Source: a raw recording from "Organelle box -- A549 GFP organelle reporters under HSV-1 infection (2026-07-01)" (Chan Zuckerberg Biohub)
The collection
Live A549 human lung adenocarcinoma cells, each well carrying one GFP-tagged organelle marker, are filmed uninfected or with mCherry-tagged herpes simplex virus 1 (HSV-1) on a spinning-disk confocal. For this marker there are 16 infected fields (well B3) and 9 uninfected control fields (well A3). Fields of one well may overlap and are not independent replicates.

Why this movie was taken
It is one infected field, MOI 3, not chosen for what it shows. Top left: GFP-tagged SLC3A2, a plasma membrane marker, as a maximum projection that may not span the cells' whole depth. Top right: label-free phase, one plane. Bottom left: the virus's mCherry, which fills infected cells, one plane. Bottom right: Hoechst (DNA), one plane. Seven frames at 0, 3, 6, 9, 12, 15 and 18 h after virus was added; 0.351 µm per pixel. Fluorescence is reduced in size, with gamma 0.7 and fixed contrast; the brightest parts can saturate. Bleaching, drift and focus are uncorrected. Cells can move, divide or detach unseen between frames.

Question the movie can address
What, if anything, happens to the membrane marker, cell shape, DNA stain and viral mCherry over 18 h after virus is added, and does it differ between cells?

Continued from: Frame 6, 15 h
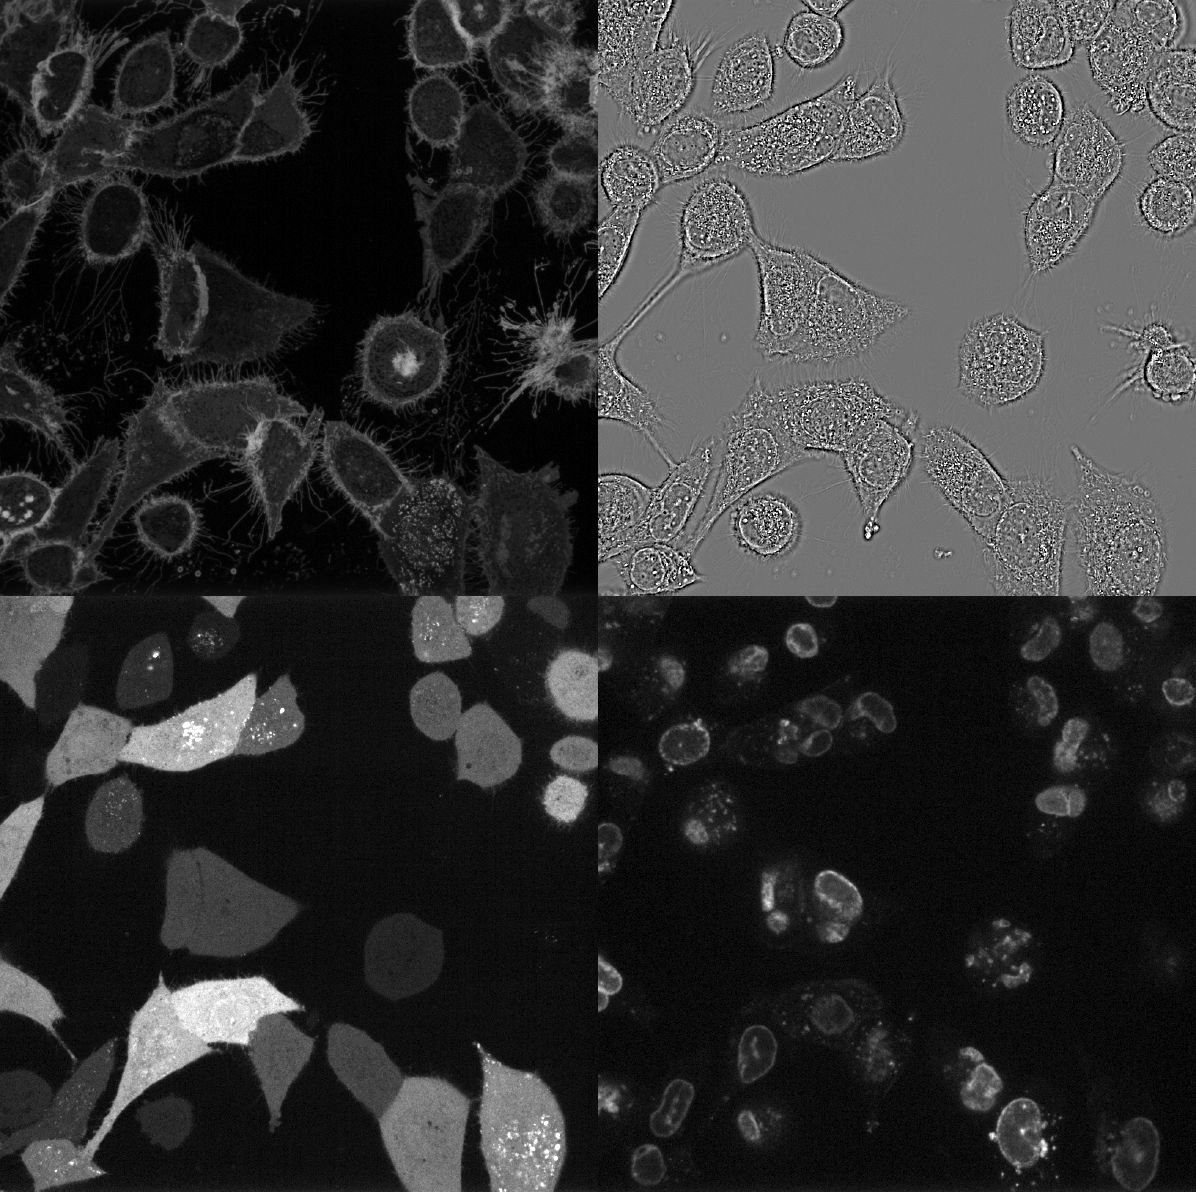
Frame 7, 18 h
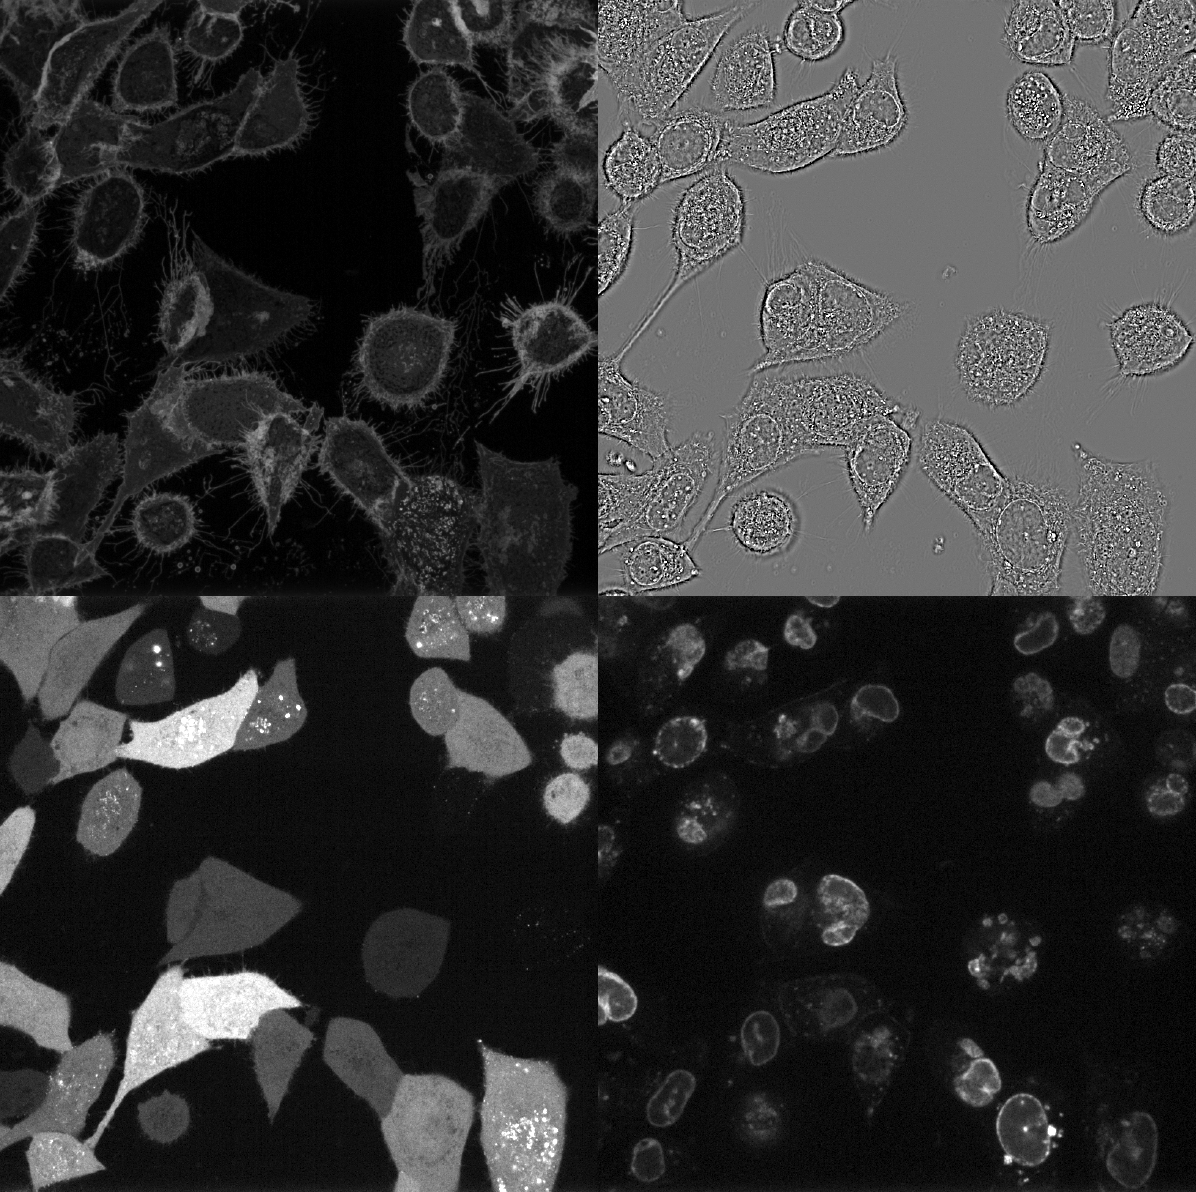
Infection is still advancing unevenly at 18 h, and late expressers can regain spread area. The contracted, barely positive cell at the upper left has stretched into a broad spindle as its mCherry rose, and the puncta-rich expresser's small neighbour now has a larger, rounder nucleus with a sharp Hoechst rim, consistent with growing replication compartments. SLC3A2 still outlines the cells, but its mean signal per cell area is about half that at 0 h; uninfected fields lose little, so bleaching alone does not explain it.

Other nuclei follow a different course. The low-mCherry round cell's DNA is now in separate globules, strengthening the case for fragmentation or many small nuclei, yet the cell keeps widening, stays attached and its mCherry rises. Its central SLC3A2 mass has given way to small puncta, through dispersal or movement out of the projection. The SLC3A2-bright cell has partly re-spread and shows several faint Hoechst bodies among bright dots like those it had from the start; its mCherry is limited to puncta, so a fragmented nucleus is uncertain there.

SLC3A2 puncta have coarsened slightly in the lower expresser, probably in enlarged endosomal or secretory compartments. The central pair's mCherry stays matched, which keeps partial fusion plausible, while the persistent seam and marked contact argue against complete fusion.

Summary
HSV-1 expresses its genes and replicates in the nucleus, and its products then remodel chromatin and membrane traffic. SLC3A2 (CD98hc) sits at the surface with transporter light chains and β1 integrins. At 0–3 h the A549 cells are mostly spread and SLC3A2 marks contacts and ruffles; at 3 h mCherry is just detectable in one cell, perhaps two. By 6 h many cells have retracted, leaving SLC3A2-labelled fibres on the substrate, while only a few clearly express mCherry. From 9 h expression spreads and strengthens asynchronously, through uneven initial infection, delayed expression or secondary spread. Several expressers exchange textured nuclei for pale interiors with Hoechst rims, consistent with replication compartments displacing chromatin (PMC6832731). Cell cover falls from 80% to about 52% by 12 h, then holds as some expressers spread again. SLC3A2 still outlines cells at 18 h at about half its initial signal, and several expressers gain internal SLC3A2 structures. One weak expresser ends with its DNA in separate clumps yet remains attached.

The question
The movie, read beside three uninfected fields, answers much of this. mCherry rises from a trace (3 h) through a few cells (6 h) to about 90% of cell area (18 h), with large differences in timing and level. Rimmed nuclei accompany expression in several cells (9–18 h), but not uniformly. Cells retract (6–9 h) whether or not mCherry is detectable, and some later re-spread (12–18 h). In uninfected fields cells instead fill the gaps (about 72% to 97% cover) and no comparable retraction appears, so retraction goes with the infected well; since most cells turn positive later, many retracting negatives were probably already infected. Mean SLC3A2 signal per cell area halves here and falls 50–70% in two other infected fields, against 0–16% in uninfected ones, so bleaching is not the main cause. It also falls by more than half over a strong expresser that stays flat, favouring real loss over a rounding effect, though projection depth may contribute. Nuclear Hoechst also dims faster than in uninfected fields, partly because rounded cells lift nuclei out of the plane. Internal pools do not follow mCherry level. Each condition is one well, so well effects are not excluded.

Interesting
1. DNA breaks into clumps in the round, weakly mCherry-positive cell (patchy at 9 h, separate by 18 h), while that cell widens and its mCherry rises. Apoptosis, or many small nuclei after a failed mitosis, could explain this, and continued widening fits the second better. A rounded cell in an uninfected field also has scattered DNA, so infection need not be the cause. I am fairly confident of the clumping, not of its cause. Cleaved caspase-3, lamin and ICP4 staining, with caspase inhibition, would test it.

2. Cells regain spread area as mCherry rises (12–18 h), including the puncta-rich expresser and its small neighbour. An early contraction linked to infection may relax, or the virus may alter contractility later. The shape change is clear; the cause is not. Denser imaging with UV-inactivated virus and mock inoculum, with paxillin and myosin markers, would separate these.

3. The central pair's mCherry differs about 1.5-fold at 9–12 h and is equal at 15–18 h, while touching expressers elsewhere stay unequal. Partial fusion is plausible, but SLC3A2 and a seam still mark the contact. Photobleaching one partner's mCherry would test continuity.

4. SLC3A2 puncta multiply and coarsen in the lower expresser (12–18 h), with other internal structures in the puncta-rich expresser and in weak expressers, perhaps from endocytosis or disturbed secretion. The accumulation is clear, but its identity and link to infection are uncertain: the strongest expresser lacks it, and some uninfected cells also hold internal pools. Surface-antibody pulse-chase with EEA1, LAMP1, Golgi and viral glycoprotein staining would show its source.

